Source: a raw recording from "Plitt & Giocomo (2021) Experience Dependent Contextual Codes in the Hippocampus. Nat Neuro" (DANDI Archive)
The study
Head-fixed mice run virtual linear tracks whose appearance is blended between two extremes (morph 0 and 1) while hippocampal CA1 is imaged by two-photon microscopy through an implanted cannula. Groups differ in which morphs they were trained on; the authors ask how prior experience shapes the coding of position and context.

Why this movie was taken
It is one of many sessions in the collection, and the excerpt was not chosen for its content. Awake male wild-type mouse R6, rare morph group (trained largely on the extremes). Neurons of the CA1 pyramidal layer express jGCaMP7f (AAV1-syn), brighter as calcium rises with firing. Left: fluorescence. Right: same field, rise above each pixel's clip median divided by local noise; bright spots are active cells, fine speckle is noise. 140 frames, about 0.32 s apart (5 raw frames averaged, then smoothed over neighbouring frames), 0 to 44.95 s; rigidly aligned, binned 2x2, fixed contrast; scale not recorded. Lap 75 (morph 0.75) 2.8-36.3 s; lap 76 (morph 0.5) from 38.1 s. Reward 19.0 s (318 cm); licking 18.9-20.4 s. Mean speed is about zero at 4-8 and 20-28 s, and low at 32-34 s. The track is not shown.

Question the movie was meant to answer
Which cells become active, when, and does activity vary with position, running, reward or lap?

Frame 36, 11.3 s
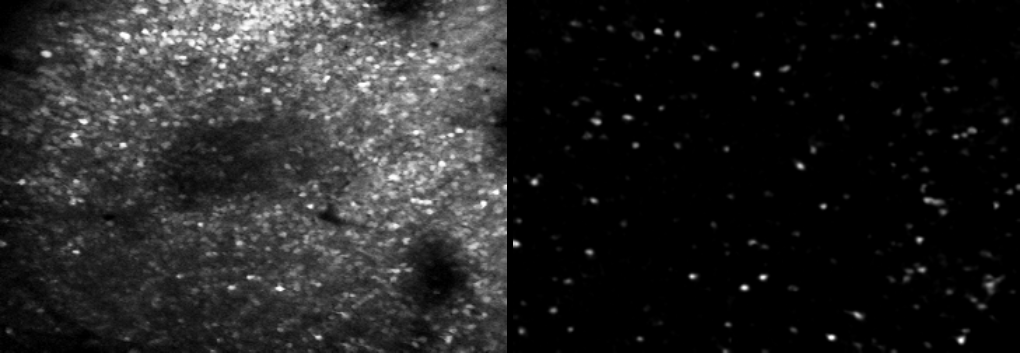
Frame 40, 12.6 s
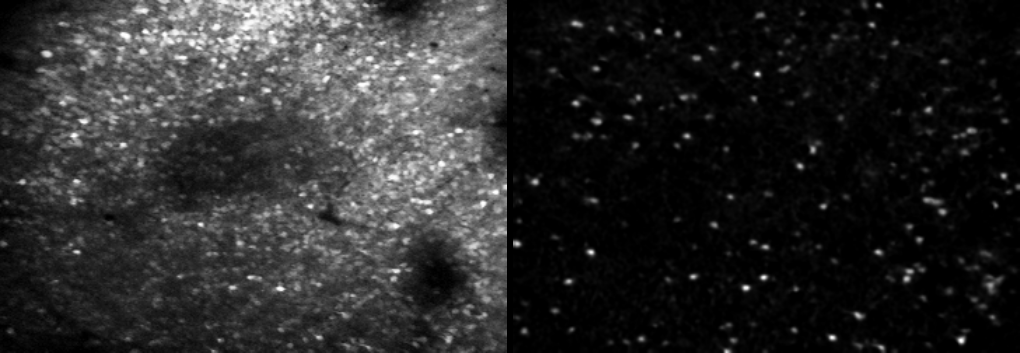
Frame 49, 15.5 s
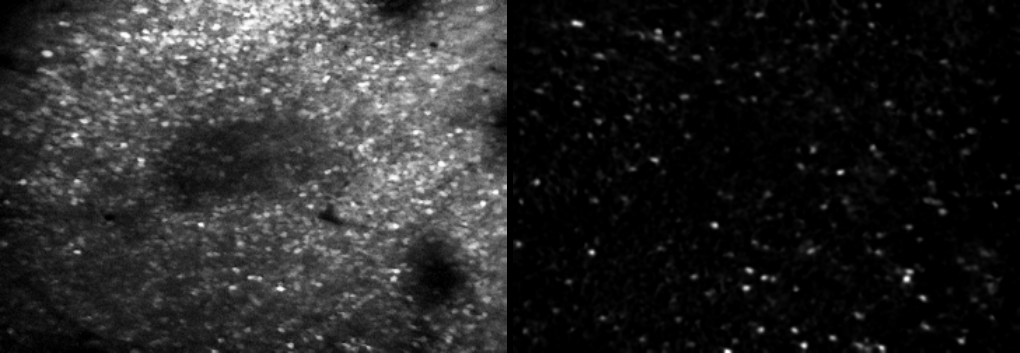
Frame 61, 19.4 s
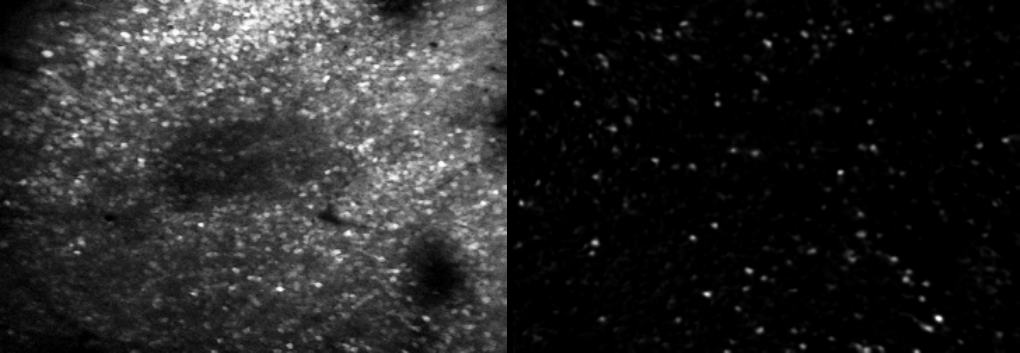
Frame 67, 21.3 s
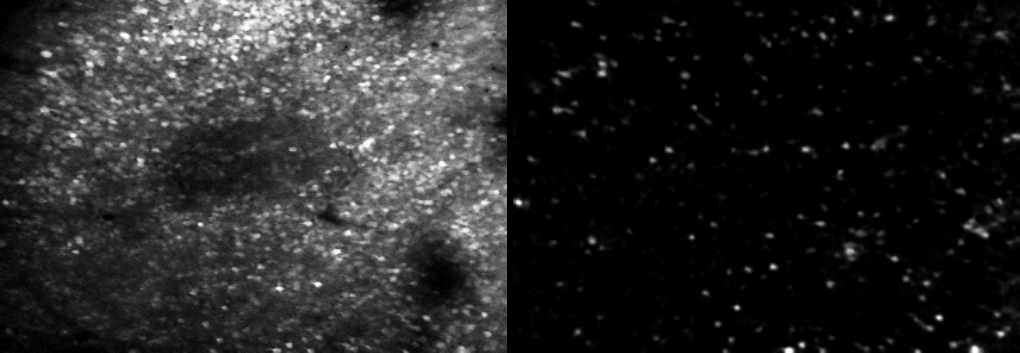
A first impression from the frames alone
Same cells return early in both laps despite different morphs. The pair beside the dark patch switches on during 11.3-12.6 s in lap 75, fades by about 19 s, and reappears at the same two spots from 43.7 s in lap 76. The notes count 25 of about 60 late risers as having also risen at 9.4-15.6 s, against about 10 expected by chance, and only two that rose late in lap 75. Running occurred in both parts of lap 75, so position is favoured over running. This suggests a map partly shared between morphs 0.75 and 0.5 in a mouse trained mainly on the extremes, but it is a single repeat.

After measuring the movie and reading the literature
Many early-lap hippocampal cells return next lap
Of 76 hippocampal spots that lit up early on one lap of a virtual corridor, 32 lit up again early on the next, differently blended lap (about 17 expected by chance), as cells sharing one map would, although the two laps do not show that each cell fired at the same exact place.

What could not be shown comes first. The clip holds one full lap and the start of another, so the needed test, position-binned activity over all laps by morph and matched for speed, cannot be run. The version I could run, whether each recurring cell rises at the same position in both laps, was negative: 9 of 32 within 30 cm, as expected by chance.

The recurrence itself is real. Two adjacent cell bodies beside the dark patch brighten early in lap 75, decay slowly, and brighten to nearly the same height early in lap 76. It is in raw fluorescence and local. Their half-rise lies 30-75 cm further along in lap 76.

They belong to a group. After merging duplicate spots, 32 of 76 early risers recur after 42.3 s, where 17 are expected; 13 of the 32 had no rise in between at 16-38 s. Sliding a window through lap 75, the match is best at 12.2-12.8 s and lower everywhere outside 8.6-15.6 s, the next best being another run onset. The excess survives brightness regression and removal of cells that rise at other run onsets.

Position is the likeliest cause but running is a fair rival, and the first reader set it aside too quickly. In both laps the mouse slows near 65 cm and restarts. Against running as the whole cause, the pair starts rising before the restart and ignores two later runs. A second recording of overlapping tissue in the same mouse, rec_566, helps: over its first 22 s the cells follow lap 75's order from about 270 cm to lap end, better than block-shuffled time; from 26 s they resemble lap 75's early stretch, with borderline order, and both cells of the pair rise there. It has no behaviour record.

The match is coarse. Population vectors agree at 100-200 cm, not at 0-100 cm, and similarity by offset does not peak at zero, unlike F2 (0.5 vs 0), R2 (0.25 vs 0) and R3 (0 vs 0), where it does. R3's 0.5 vs 0 pairs match little or not at all. These are illustrations with one or two lap pairs each.

Seen: the same cells return in an early stretch of two laps with different nominal morph, in one mouse. Untested: cause, which learned map is shared, whether these cells ignore morph, and whether the map switched near 65 cm in lap 76.

Averaging and binning cannot produce the return; the short excerpt limits what it means. The source paper could not be opened, but its stated question covers this, and shared or switching maps in intermediate environments are established. The result is ordinary.

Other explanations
1. Restart of running after a pause near 65 cm, or locomotion and focus change at run onset. About 0.2 as the main cause. For: both matched epochs include a slow-down then a run; the best-matching window (12.2-12.8 s) is a run restart; the 28.4 s run onset is the next best (1.80x, 1.63x after regression); cell-by-cell positions do not agree. Against: later run onsets match less; excess survives leaving out their risers; the pair rises before the restart; rec_566 ordering.
2. Cells with fields tied to distance or landmarks common to all morphs, rather than a shared context map. Cannot be separated here; compatible with the main reading; about 0.3 as a contributor.
3. Generally active cells. Mostly rejected: other windows are at or below chance, though 19 of the 32 also rose at some time in 16-38 s.
4. Duplicate spots or neuropil. Reduces numbers from 55 to 32 but not the ratio.
5. Drift, splicing or display scaling. Rejected for the pair; under 0.02.

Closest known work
Nearest paper opened: PMC7282808, Sanders et al. 2020 (passages). Same: intermediate environments may share or switch maps depending on training; reviews Wills, Leutgeb and Colgin. Differs: theory, mostly rats in real enclosures. Left as new: nothing general; only this instance in one mouse. 
PMC4046921 (passages): same, morph axis and population-vector comparison, gradual or abrupt transitions; differs, network model. 
PMC10120768 (passages): same, two-photon VR in CA1/RSC and position-correlated cells; it reports RSC cells keeping their map through cue change; differs, no morph continuum. PMC13092332 (passages): cites the source paper for remapping; no morph test in the passages seen. 
PMC8893323 (source; tried, not openable): closest in data and question, content not verified. 
PMC13199309 (term search only): no match.

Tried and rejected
Went against the reading: cell-by-cell position agreement (9 of 32, p=0.51); onset order between laps (n.s.); offset profile not peaked at zero; no match at 0-100 cm; brighter half of spots only 5 of 26 (2.7 expected); lap-76 order in rec_566 about equal forward and reversed (0.189 against 0.180); 26-36 s order borderline (p=0.05). Late risers of lap 76 taken alone are not co-active in rec_566 (0.007 against 0.004, p=0.23), although the both-lap set is (0.036, p=0.002), as are the risers at 8.6-15.6 s (0.016, p=0.012) and also an unrelated set, the 20-28 s risers (0.015). Not usable: rec_571 does not register to the main field (0.053). Discarded: a 10.4-38.8 s match (0.41) seen only after brightness regression.
Processing: 2x2 binning, averaging of 5 frames and temporal smoothing (record) blur onset times by under a second and could merge neighbours, but cannot make the same spots brighten 31 s apart. A clip-median baseline affects only the right panel; measurements used the left. The 45 s excerpt could mislead, as it holds one full and one partial lap.

